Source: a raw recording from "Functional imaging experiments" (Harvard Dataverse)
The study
27 head-fixed adult female Drosophila on an air-supported ball were imaged by two-photon microscopy, with one mushroom body output neuron type (MBON03, MBON04 or MBON22) labelled per fly. Each fly had five 5-min trials: alone, before (second fly out of sight), during, after-1h and after-2h. Flies were single- or group-housed (inferred from file labels).

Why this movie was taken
One recording of many, not selected for its content; it may be uneventful. It is trial 3 of a group-housed fly, with the second fly just let into the arena; the alone trial is the control. There is no timed stimulus; walking and encounters are not shown. MBON04 (beta'2mp-bilateral) neurites express GCaMP6s and tdTomato. Panels show one field: top, GCaMP6s (green, calcium); middle, dF/F, black (0 or less) to pale yellow (2.5 or more), F0 being each pixel's 20th percentile in this movie; bottom, tdTomato (magenta, calcium-insensitive). Single plane, 0.311 µm/pixel, orientation unknown; 300 frames 1.00 s apart, each a mean of 8 raw frames, aligned on tdTomato and smoothed. Focal drift, deformation and bleaching are uncorrected, so changes shared with tdTomato may not be calcium. Edges may be reflection-filled. The authors excluded the first minute because scanning onset appeared to affect fluorescence.

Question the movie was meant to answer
What is calcium activity in MBON04 neurites like, over time and across the field, in this trial?

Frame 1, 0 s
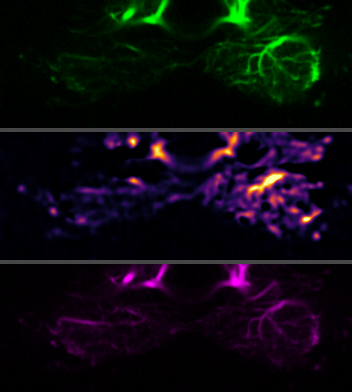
The labelled cells are MBON04 neurons, output neurons of the mushroom body. From other work, their dendrites collect cholinergic input from Kenyon cells in the beta'2 compartment, where dopamine neurons adjust those synapses, and they release glutamate in both hemispheres, which can bias approach or avoidance. In this plane the neurites form two arbors flanking the midline, with thick processes above them and thin fibres crossing between the sides. I cannot tell dendrite from axon here. GCaMP6s reports calcium that enters as the neurons depolarise, while tdTomato marks the same membranes regardless of calcium. The trial asks whether a newly admitted fly accompanies changes in this output, but encounters are unseen and the alone trial is needed for comparison.

At the start, calcium appears elevated over its later low level, most strongly in one arbor: its main branch reaches the top of the dF/F scale, with patches along finer twigs. The thick midline processes are also raised, and the opposite arbor only weakly. The opposite arbor's long neurite is clear in tdTomato yet dim in GCaMP6s, so the asymmetry is probably not just labelling, though focal plane and indicator expression could contribute. Scanning onset may itself drive this early state, so I would not attribute it to the second fly.

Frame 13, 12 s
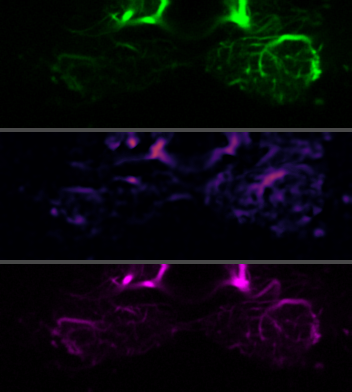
MBON04's raised early calcium falls at different times on the two sides, and a small tissue shift arrives only at the end of the fall. In the opposite arbor the GCaMP6s/tdTomato ratio drops by about a fifth between 1 and 4 s. The stronger arbor instead holds up, rises slightly again at 7 s, then loses about 14% of its GCaMP6s by 10 s while tdTomato falls only 3% and keeps the same branch pattern. That fits a real calcium fall as a scanning-onset response wanes. Bleaching adds to it, since tdTomato dims too, but bleaching alone would not produce the 7 s rebound or the different timing.

Between 10 and 12 s the decline continues in the stronger arbor as tdTomato begins to show different neurite segments: the main branch becomes more arched, inner twigs fade, and the opposite long neurite changes shape. The tissue has probably shifted or deformed, perhaps with the fly's movement, so this last part mixes a calcium drop with a change of sampled neurites. The hottest dF/F on the main branch may partly reflect its position over pixels with low F0, rather than calcium alone.

The stronger arbor still has bright GCaMP6s after the drop, so the side difference looks persistent, not a brief one-sided response.

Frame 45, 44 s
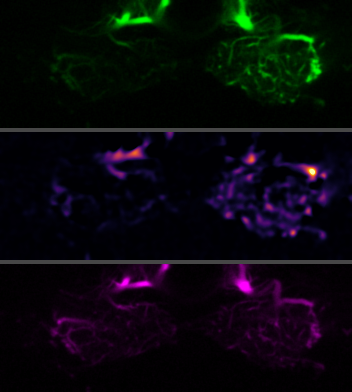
MBON04 probably shows a small shared calcium fluctuation here: activity rises a little by about 37 to 39 s and falls on both sides by 41 s. Before that, the brief flare of the main branch and midline processes at 17 s is mostly tissue moving back towards its place at the start of the trial, since the twigs do not brighten with it and the whole arbor's GCaMP6s is if anything lower. At 39 s the stronger arbor instead carries a low, even dF/F across its fine twigs, about a tenth above 22 s at nearly the same tissue position. From 38 to 41 s GCaMP6s then falls by about 15% in both arbors, while tdTomato falls 4% in one and not at all in the other. A fall shared by both sides with so little structural change fits waning calcium better than movement.

By 44 s the tissue has moved: in tdTomato the main branch straightens, inner twigs reappear and the crossing fibres fade. This carries the neurites further in the direction of the 10 to 12 s shift, not back. The new dF/F hotspots lie on these newly placed neurites, so they are poor evidence of local firing. The opposite arbor is well labelled by tdTomato yet stays dim in GCaMP6s, so the side difference survives both shifts.

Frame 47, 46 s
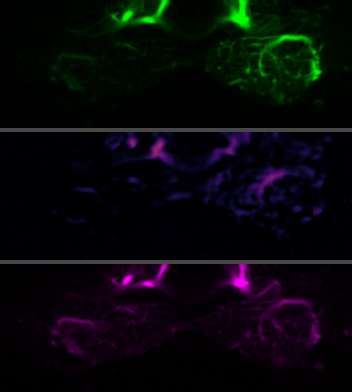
MBON04's neurites are moving back towards their earlier position, so the loss of dF/F hotspots over these two seconds is mostly a change in which membrane is sampled, not the end of a burst. By 46 s tdTomato again shows the stronger arbor's arched main branch, with its curved daughter branch and the crossing fibres, while the twigs seen at 44 s fade. GCaMP6s follows the same rearrangement. A brief body movement or muscle contraction could have displaced the brain, but behaviour is not shown.

At 45 s both arrangements appear partly superimposed, with low, even dF/F across the arbor. That probably reflects averaging or smoothing across the movement, so diffuse dF/F is safest as evidence of calcium when tdTomato shows the tissue still.

At 46 s moderate dF/F remains on the main branch and midline processes, where residual misalignment and calcium cannot be separated. The opposite arbor stays dim in GCaMP6s.

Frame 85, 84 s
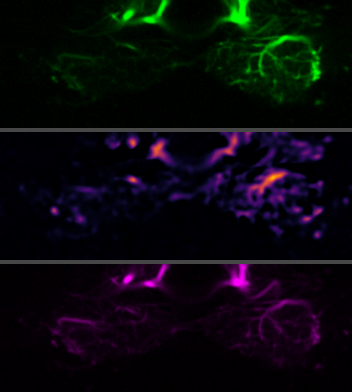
MBON04 undergoes a bilateral calcium rise beginning at about 79 s and established by 81 s, superimposed on continuing tissue movement. Before it, calcium is low on both sides, lowest in the opposite arbor near 53 and 65 s, with brief partial recoveries near 57 and 68 s. From 59 to 71 s the remaining hotspot moves from the inner slope of the stronger arbor's main branch to its outer shoulder, and by 78 s it is back on the inner slope. This alternation looks like tissue position rather than activity passing along the branch.

From 78 to 81 s GCaMP6s rises by about 17% in the stronger arbor and 40% in the opposite one, while tdTomato rises only 6 to 7%. By 84 s dF/F also spreads through fine twigs and patches of the opposite arbor. GCaMP6s remains higher on both sides than at earlier moments when the tissue lay in nearly the same place (28 to 33 s and 56 s), by about 10% and 20% relative to tdTomato. Shared calcium entry is therefore the best reading. tdTomato also shows a more sloping main branch, so the strongest edge hotspots probably remain inflated by displacement. The rise falls after the scanning-onset minute, but without behaviour it cannot be tied to the second fly. GCaMP6s remains much dimmer in the opposite arbor.

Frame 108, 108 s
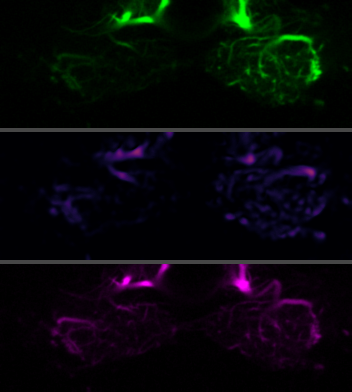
MBON04 stays at the raised calcium level it reached by 81 s, with small fluctuations but no new burst. The same dF/F map, with the inner slope of the stronger arbor's main branch, the midline processes and the same small patches in the opposite arbor, fades at 88 s and returns almost unchanged at 92 and 100 s. Hotspots tied this closely to one tissue position, shown by the sloping branch in tdTomato, are more likely displaced neurites over low-F0 pixels than repeated firing. Beneath them, the GCaMP6s/tdTomato ratio of both whole arbors stays about a tenth or more above its level at 62 to 78 s right through to 108 s, so the rise itself outlasts the changes in hotspots. A dip near 97 s, of about 4% in the stronger arbor and 10% in the opposite one, comes with almost no change in tdTomato and could be a small calcium fluctuation.

Between 104 and 108 s the tissue moves again: tdTomato shows the main branch's outer shoulder strengthening, its inner slope fading and the midline processes reshaping. The lower dF/F is therefore not evidence that MBON04 fell silent, as GCaMP6s remains bright across the stronger arbor and the side difference persists.

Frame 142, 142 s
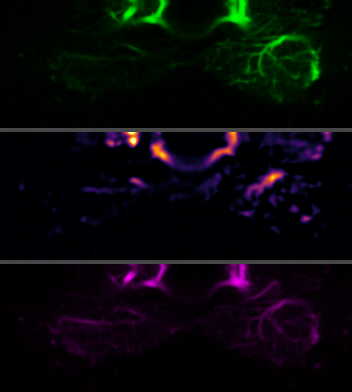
MBON04 passes through one slow, bilateral calcium cycle, falling, rising and falling again, before new membrane enters the plane at 142 s. From 108 to 119 s the GCaMP6s/tdTomato ratio falls by about a tenth in both arbors while tdTomato barely changes, which fits falling calcium better than movement.

From 119 to about 125 s GCaMP6s recovers by 22 to 25% on both sides, with tdTomato changing by only 3 to 4%. The neurites are slightly displaced by then, but the signal also exceeds that at earlier times with nearly the same tissue position, so most of the rise is probably calcium. It ebbs from then to a low near 139 s, including across moments when the tissue returns to the same place. Both sides follow this cycle together, as expected if they share input or if one cell's neurites reach both.

By 142 s tdTomato shows reshaped midline processes curving towards each other, a straighter neurite in the opposite arbor and a sloping main branch in the stronger one. The hottest dF/F follows these displaced segments, while the opposite arbor dims in GCaMP6s and tdTomato together, arguing against a neuron-wide burst. The faint arch joining the midline processes is probably part of MBON04's bilateral crossing.

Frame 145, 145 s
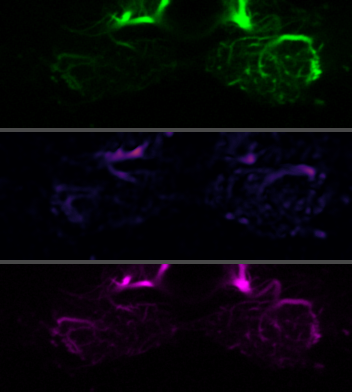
MBON04's neurites slide back towards their earlier position, so the loss of the hottest dF/F is mainly a change of sampled membrane rather than the end of a calcium burst. The pattern only weakens at 143 s, then largely collapses by 144 s as tdTomato shows the main branch of the stronger arbor flattening and the opposite arbor's straight neurite becoming hooked. The arch joining the midline processes also leaves the plane, so its loss says nothing about signalling between hemispheres.

By 145 s low dF/F extends through fine twigs of both arbors, with stronger patches on the midline processes and the main branch's outer shoulder. GCaMP6s in the opposite arbor is about a quarter brighter than at 142 s, but tdTomato there is a fifth brighter too, and in the stronger arbor both rise by about 5%. Most of this brightening is therefore membrane returning to focus, with little room for a calcium change over these three seconds. The side difference in GCaMP6s persists.

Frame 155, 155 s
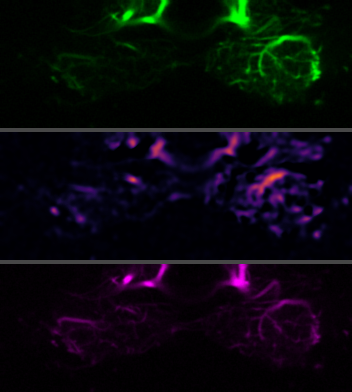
MBON04 probably undergoes a modest bilateral calcium rise as its tissue returns to the position seen around 84 to 100 s. By 147 s the familiar map is back: the inner slope of the main branch, the midline processes with their faint connecting arch, and small patches in the opposite arbor. Those hotspots mostly reflect sampled membrane, and they weaken at 148 s.

The fine twigs tell more. By 148 s the opposite arbor's GCaMP6s/tdTomato ratio is about 11% above its 146 s value at the same tissue position. At 150 to 152 s low dF/F also fills the stronger arbor evenly, and by 152 s both arbors stand about 7% above 146 s. tdTomato changes only slightly, so calcium entry shared by both sides is the likelier cause, with the opposite arbor slightly ahead.

By 155 s the slope and midline hotspots are hotter, yet gaps between twigs darken. Both GCaMP6s and tdTomato show a more sloping branch, with its curved daughter and an inner spoke clear and the outer shoulder dimmer. This sharpening is therefore mainly further displacement, not a convincing burst. The opposite arbor remains dim in GCaMP6s.

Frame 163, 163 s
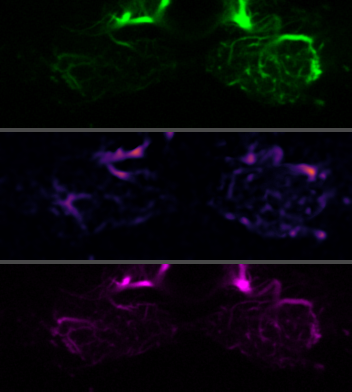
MBON04's neurites rock between two tissue positions here, with no calcium burst that stands apart from the movement. The sloping-branch position holds at 156 s with somewhat weaker dF/F. By 158 to 159 s dF/F favours the main branch's outer shoulder, by 160 s it partly returns to the inner slope and midline processes, and by 163 s the shoulder dominates again. tdTomato confirms the final rearrangement: the main branch flattens, its curved daughter fades, and a forked neurite and a hooked fibre sharpen in the opposite arbor. The new hotspots there follow those structures, so they do not show that activity has crossed the midline.

Underneath the rocking, both arbors hold a raised calcium level. At 163 s the GCaMP6s/tdTomato ratio matches that at 158 s in the same position, and it is about 8% higher in the stronger arbor and 24% higher in the opposite one than at 137 s, when the tissue also lay in nearly the same place. The low, even dF/F at 158 to 159 s therefore probably contains some calcium as well as blending between positions. GCaMP6s stays much brighter in the same arbor.

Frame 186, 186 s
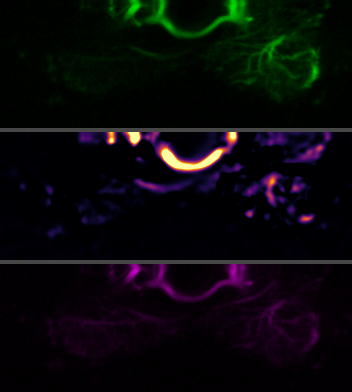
MBON04's calcium falls on both sides between 163 and 167 s, and much later its neurites undergo the largest displacement so far, at 186 s. In the fall, GCaMP6s drops by about 14% in the stronger arbor and 28% in the opposite one, against 6% in tdTomato, and it stays below the level at 158 to 161 s in nearly the same tissue position. The opposite arbor recovers gradually by about 180 s, but the stronger arbor stays low until the displacement, so here the two sides partly separate.

The tissue keeps rocking meanwhile: the main branch is short and straight at 165 and 176 s and arched at 167 and 182 s, and the bright outer-shoulder maps at 171 to 175 s come and go with that position. They are not a recovery of the stronger arbor.

At 186 s a thick, continuous bridge joins the two midline processes in both GCaMP6s and tdTomato. It crosses a gap that was previously almost empty, where F0 was very low, so its saturated dF/F is newly sampled membrane rather than a burst. This strengthens my earlier reading of the faint arch as a bilateral crossing, but does not show activity travelling along it. The stronger arbor now exposes branches radiating from a short trunk, dimmer in both channels than at 182 s. What moved the brain is unseen; a body movement is only a guess.

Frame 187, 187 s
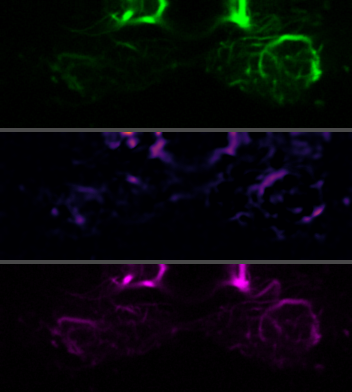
MBON04's neurites spring back within about a second, so the collapse of saturated dF/F is the midline bridge leaving the focal plane, not the end of a calcium burst. The bridge disappears almost completely from tdTomato as well as GCaMP6s, leaving only faint stubs at the midline processes. The crossing itself presumably still joins the two sides, just at another depth. So brief a displacement fits a transient movement of the fly, though behaviour is unseen.

In the stronger arbor, the radiating branches give way to the arched main branch and its curved daughter. GCaMP6s and tdTomato brighten together there and in the midline processes, as expected when membrane returns to focus. Modest dF/F remains on the inner slope and midline processes, where residual displacement cannot be separated from calcium.

The opposite arbor's hooked neurite is now almost as strong in tdTomato as the main branch, yet far dimmer in GCaMP6s. This supports a real side difference, in either resting calcium or indicator expression.

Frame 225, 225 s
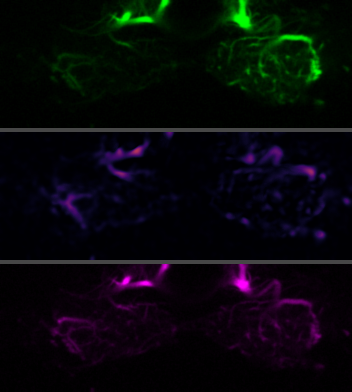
MBON04's neurites are displaced a second time at 190 to 191 s, then settle into milder rocking over which both arbors show modest calcium fluctuations. At 191 s the bridge between the midline processes returns at about 60% of its 186 s brightness in both GCaMP6s and tdTomato, and the stronger arbor again shows radiating spokes. By 193 s it has left the plane, so this saturated dF/F is also newly sampled membrane.

With the tissue back, the stronger arbor's GCaMP6s/tdTomato ratio rises by about a tenth from 193 to 197 s, and low dF/F fills its fine twigs. Both sides then fall by 200 s to below their level at 195 s in a similar position, which suggests a small calcium rise and decline. The ratio rises again by about 207 s and dips near 214 s. The sharp outer-shoulder map at 206 s, with dark gaps between twigs, mainly reports displacement.

At 219 s low dF/F spreads through the stronger arbor's fine twigs. The ratio is 6 to 7% above 212 s on both sides with tdTomato unchanged, so shared calcium entry is likely, though small. By 225 s the shoulder map returns, hotter than at 200 s but milder than at 206 s, following the tissue shift. GCaMP6s remains dimmer in the opposite arbor.

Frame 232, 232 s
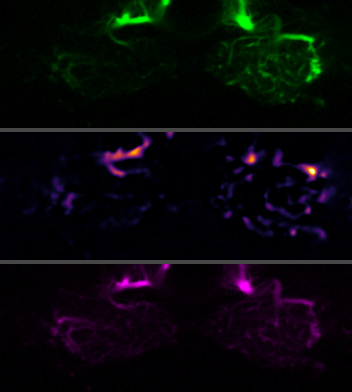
MBON04's neurites jump to another tissue position between 225 and 226 s and then stay there, so the sharp rise in dF/F is mainly newly sampled membrane rather than a calcium burst. In tdTomato, the stronger arbor's main branch becomes shorter and straighter, its curved daughter fades, and a fibre passes its inner end to descend into the arbor. The hottest dF/F is confined to the outer shoulder and midline processes, with broken twig segments and dark gaps between them, as expected when displaced neurites cross low-F0 pixels.

From 226 to 232 s the map barely changes, so the displacement is sustained, unlike the brief one at 186 s. The hotspots sharpen slightly until about 230 s as the tissue settles further, but the arbors as a whole dim. From 228 to 232 s, in an almost fixed position, the GCaMP6s/tdTomato ratio falls by about 4% in the stronger arbor and 10% in the opposite one, where the forked dF/F pattern weakens. A small, shared calcium decline fits this best. The opposite arbor stays dim in GCaMP6s while tdTomato remains clear, so the side difference persists.

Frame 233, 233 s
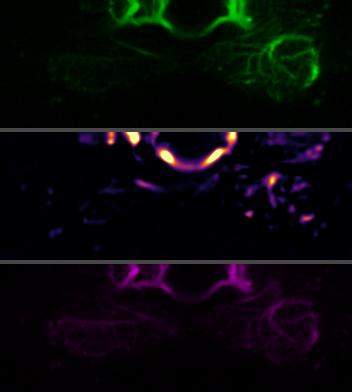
MBON04's neurites jump within a second into a plane like that at 186 s, so the saturated dF/F across the midline is again newly exposed membrane, not a burst. The arch joining the midline processes appears in both GCaMP6s and tdTomato. Its flanks saturate dF/F while its centre is fainter in both channels, probably because the centre is only partly in focus, so this gradient does not show calcium spreading across. Recurrence of the same arch supports a fixed bilateral crossing that movement brings into view.

The midline processes lose their compact bright spots and dim in both channels as their vertical branches and arch come into view, arguing against raised calcium there. The stronger arbor's straight main branch gives way to a rounded frame with internal spokes, and the dF/F hotspots follow this new geometry. In the opposite arbor, tdTomato outlines the neurites but GCaMP6s stays very dim, so the side difference persists. The displacement held from 226 to 232 s has ended; its cause is unseen.

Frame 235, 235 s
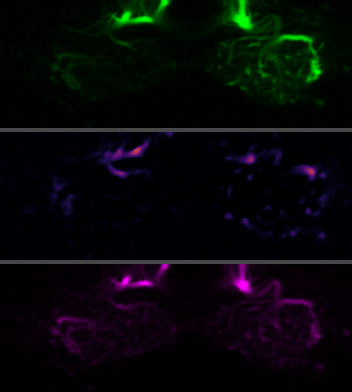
MBON04's neurites leave the bridge-exposing plane over about two seconds, so the collapse of saturated dF/F is loss of sampled membrane, not the end of a burst. At 234 s the arch and the spokes in the stronger arbor keep their shape but weaken. A decaying calcium signal could fade this way too, but tdTomato loses the arch in parallel, and the compact midline spots are already brightening in both channels. That second probably blends two tissue positions.

By 235 s the arch is essentially gone. The stronger arbor again shows a short, straight main branch with a fibre descending past its inner end, and modest dF/F sits on the outer shoulder and midline processes. This resembles the arrangement from 226 to 232 s, so that displacement was probably interrupted by the excursion rather than ended, as I wrote at 233 s.

The opposite arbor's hooked neurite rivals the main branch in tdTomato but remains dim in GCaMP6s, so the side difference persists.

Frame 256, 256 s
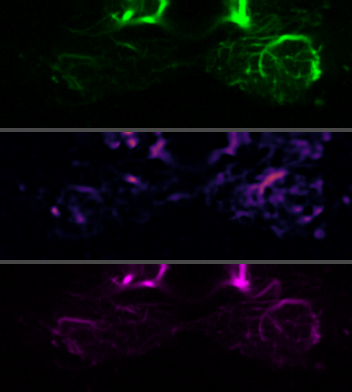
MBON04 shows a clear bilateral calcium decline from about 240 to 254 s, then a rise that begins abruptly between 255 and 256 s. By 239 s the displaced arrangement has given way to the arched main branch of the stronger arbor, and low dF/F fills fine twigs on both sides. From 240 to 254 s GCaMP6s then falls by about a fifth in the stronger arbor and nearly 40% in the opposite one, leaving only the main branch and midline processes faintly raised. tdTomato falls by just 5 to 7% and keeps almost the same branch pattern through 253 s, so waning calcium is the best reading, with slow drift or bleaching at most a small part.

From 253 to 256 s GCaMP6s jumps by about 30% in the stronger arbor and 50% in the opposite one, against 0 to 6% in tdTomato, and dF/F spreads through twigs on both sides. Calcium has therefore begun to rise in both arbors. At the same time tdTomato shows a sloping main branch with its curved daughter and inner spokes, a straighter neurite in the opposite arbor and reshaped midline processes. The strongest dF/F follows these displaced edges, and a thin crossing fibre appears in both channels, so the hotspots exaggerate the rise. GCaMP6s remains much dimmer in the opposite arbor.

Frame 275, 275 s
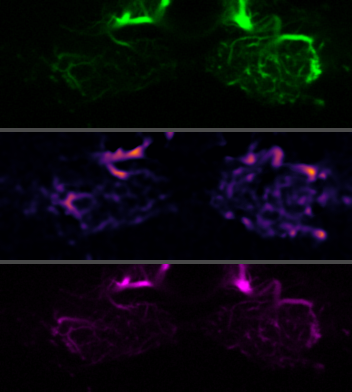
MBON04 shows its strongest calcium rise since the early elevation here, in both arbors together. It builds from 256 s to a peak at 259 to 261 s. Compared with 253 s in nearly the same tissue position, by 259 s the GCaMP6s/tdTomato ratio is about a third higher in the stronger arbor and almost 90% higher in the opposite one. tdTomato itself is only 5 to 10% brighter, too little to explain it. Low dF/F fills the fine twigs of the stronger arbor and a forked neurite opposite. A looped fibre above the stronger arbor, equally visible in tdTomato beforehand, gains dF/F smoothly from 256 to 262 s. The unsaturated parts of the thick midline processes change by only about 5%, so calcium enters mainly in the arbors. Shared input, or one cell's neurites reaching both sides (MBON04 axons project densely to both hemispheres, PMC4273437), could make the rise bilateral.

The rise decays over more than 10 s: at 265 s both arbors are still well above their 245 s level, and at 273 s they remain 15 to 35% above the trough. The sharper hotspots on the inner slope and loop at 262 s also include displacement.

By 275 s the tissue has moved: the main branch is short and straight, the loop descends past its inner end, and the opposite fork sharpens in tdTomato. The new hotspots follow these structures, and the side difference in GCaMP6s persists.

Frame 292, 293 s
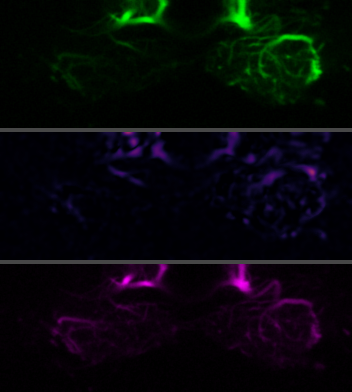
MBON04's neurites alternate between tissue positions here, while calcium declines slowly in both arbors, probably the tail of the rise that peaked near 260 s. Nearly the same map of outer-shoulder, midline and broken twig hotspots appears at 278, 284 and 290 s, weakens at 281 s and almost disappears at 287 s. This repetition fits displaced membrane better than repeated bursts. Across those three matching maps, however, the opposite arbor's fork and many of the stronger arbor's twigs dim. From 278 to 290 s GCaMP6s falls by about 4% in the stronger arbor and 12% in the opposite one, while tdTomato stays within 2%. Waning calcium fits best; GCaMP6s bleaching or imperfect return to the same plane could contribute.

By 293 s tdTomato shows the stronger arbor's arched main branch and curved daughter again, and reshaped midline processes with short stubs pointing towards each other. The low dF/F therefore mostly marks this return, not sudden silencing: GCaMP6s stays bright in that arbor and much dimmer opposite. The side difference persists, and nothing in this stretch can be attributed to the second fly.

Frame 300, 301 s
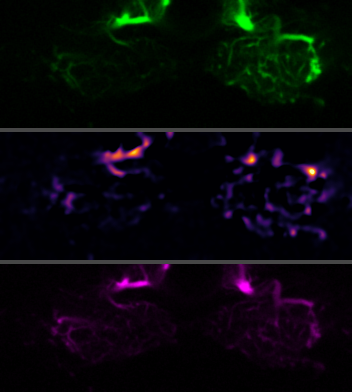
MBON04 shows another small bilateral calcium rise just before the trial ends, but the bright final dF/F is mainly another displacement. The outer-shoulder and midline hotspots appear at 294 s, weaken at 296 s, return almost unchanged by 300 s and peak at 301 s. By then tdTomato shows the stronger arbor's main branch short and straight, with the loop descending past its inner end, and dark gaps separate the twig hotspots, as in the earlier displaced maps.

Between 294 and 298 s, by contrast, low dF/F builds through fine twigs on both sides and along the opposite arbor's fork. The GCaMP6s/tdTomato ratio rises by about 10% in the stronger arbor and 30% in the opposite one over these four seconds. Compared with 287 to 288 s, when the tissue lay in nearly the same place, it is still 5% and 20% higher, with tdTomato unchanged. It falls back by 300 to 301 s. Shared calcium entry is the best explanation, with blending of tissue positions contributing at most part.

GCaMP6s stays dimmer in the opposite arbor to the end. This trial therefore shows a lasting side difference and repeated bilateral calcium fluctuations, the largest near 260 s, but without behaviour none can be assigned to the second fly.

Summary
MBON04 neurons carry mushroom body output. From other work, their dendrites sit sparsely in beta'2mp and their axons project densely to both hemispheres (PMC4273437); they release glutamate, and activating a glutamatergic group that includes them drives avoidance (PMC4273436). Here two arbors flank the midline, below thick midline processes.

Calcium was raised at the start and waned over about 12 s, first in the opposite arbor and then in the stronger one; scanning onset may have caused this, and the same fly's trials without the second fly also begin with a fall. Tissue then repeatedly shifted. One extreme exposed a bridge between the midline processes, strongest at 186 s and again at 191 and 233 s. The other showed the stronger arbor's main branch short and straight (226 to 232, 275 and 301 s). tdTomato changed with these shifts, so the hottest dF/F mainly marks newly sampled membrane.

Beneath the movement, both arbors' calcium rose and fell together. The largest event fell from 240 to 254 s, rose sharply from 255 s to a peak at 259 to 261 s, and decayed over tens of seconds. GCaMP6s stayed much dimmer in one arbor throughout.

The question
The movie answers largely. Over time, MBON04 shows an early elevation (0 to 10 s), then bilateral fluctuations every few tens of seconds. Comparing moments of nearly identical tdTomato structure, the GCaMP6s/tdTomato ratio rose by about 10 to 15% in the stronger arbor and 15 to 35% in the opposite one at 78 to 81, 117 to 125, 141 to 148, 202 to 207, 214 to 218 and 294 to 298 s, and fell at 108 to 119 and 163 to 167 s. By the same measure the rise from 253 to 259 s was about 33% and 90%, with tdTomato up only 5 to 10%, so it stands apart from movement. Residual focus changes could alter these sizes. Across the field, changes fill fine twigs in both arbors but barely touch the unsaturated parts of the thick midline processes. The saturated dF/F at 186, 191 and 233 s is not evidence of activity.

The same fly's alone trial and the trial with the second fly out of sight show similar bilateral rises, at most 16 to 22% and 30 to 40% over comparable intervals. The 253 to 259 s rise is steeper, partly because it starts from a deep trough. With one fly and no behaviour, nothing can be tied to the second fly.

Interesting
1. MBON04's arbors differ about fourfold in GCaMP6s/tdTomato, but the unsaturated parts of the two midline processes by only about 10%. The arbor difference is already present, at 3.5 to 4-fold, in the trials before the second fly entered, so it is not a response to company. Indicator expression in different cells, resting calcium or optics could cause it. Volumetric ratios across flies, followed by calcium saturation, would separate these.

2. The two arbors fluctuate together (correlation about 0.8 after the first minute, also after matching tissue position). Shared Kenyon cell or dopamine input could synchronise two cells, or one cell's neurites could supply both sides. The bridge seen at 186, 191 and 233 s could carry such output between hemispheres; I am confident of its continuity, not of its polarity. Single-cell labelling, presynaptic markers and cutting the bridge while imaging both sides would test this.

3. The neurites return to a few recurring arrangements, some held for seconds and others lasting about one. The brain may move along a preferred axis, probably depth, driven by body or proboscis muscles. Recurrence is clear; the cause is a guess. Synchronised fly video with fast volumetric imaging would test it, and would show whether calcium rises accompany movement.

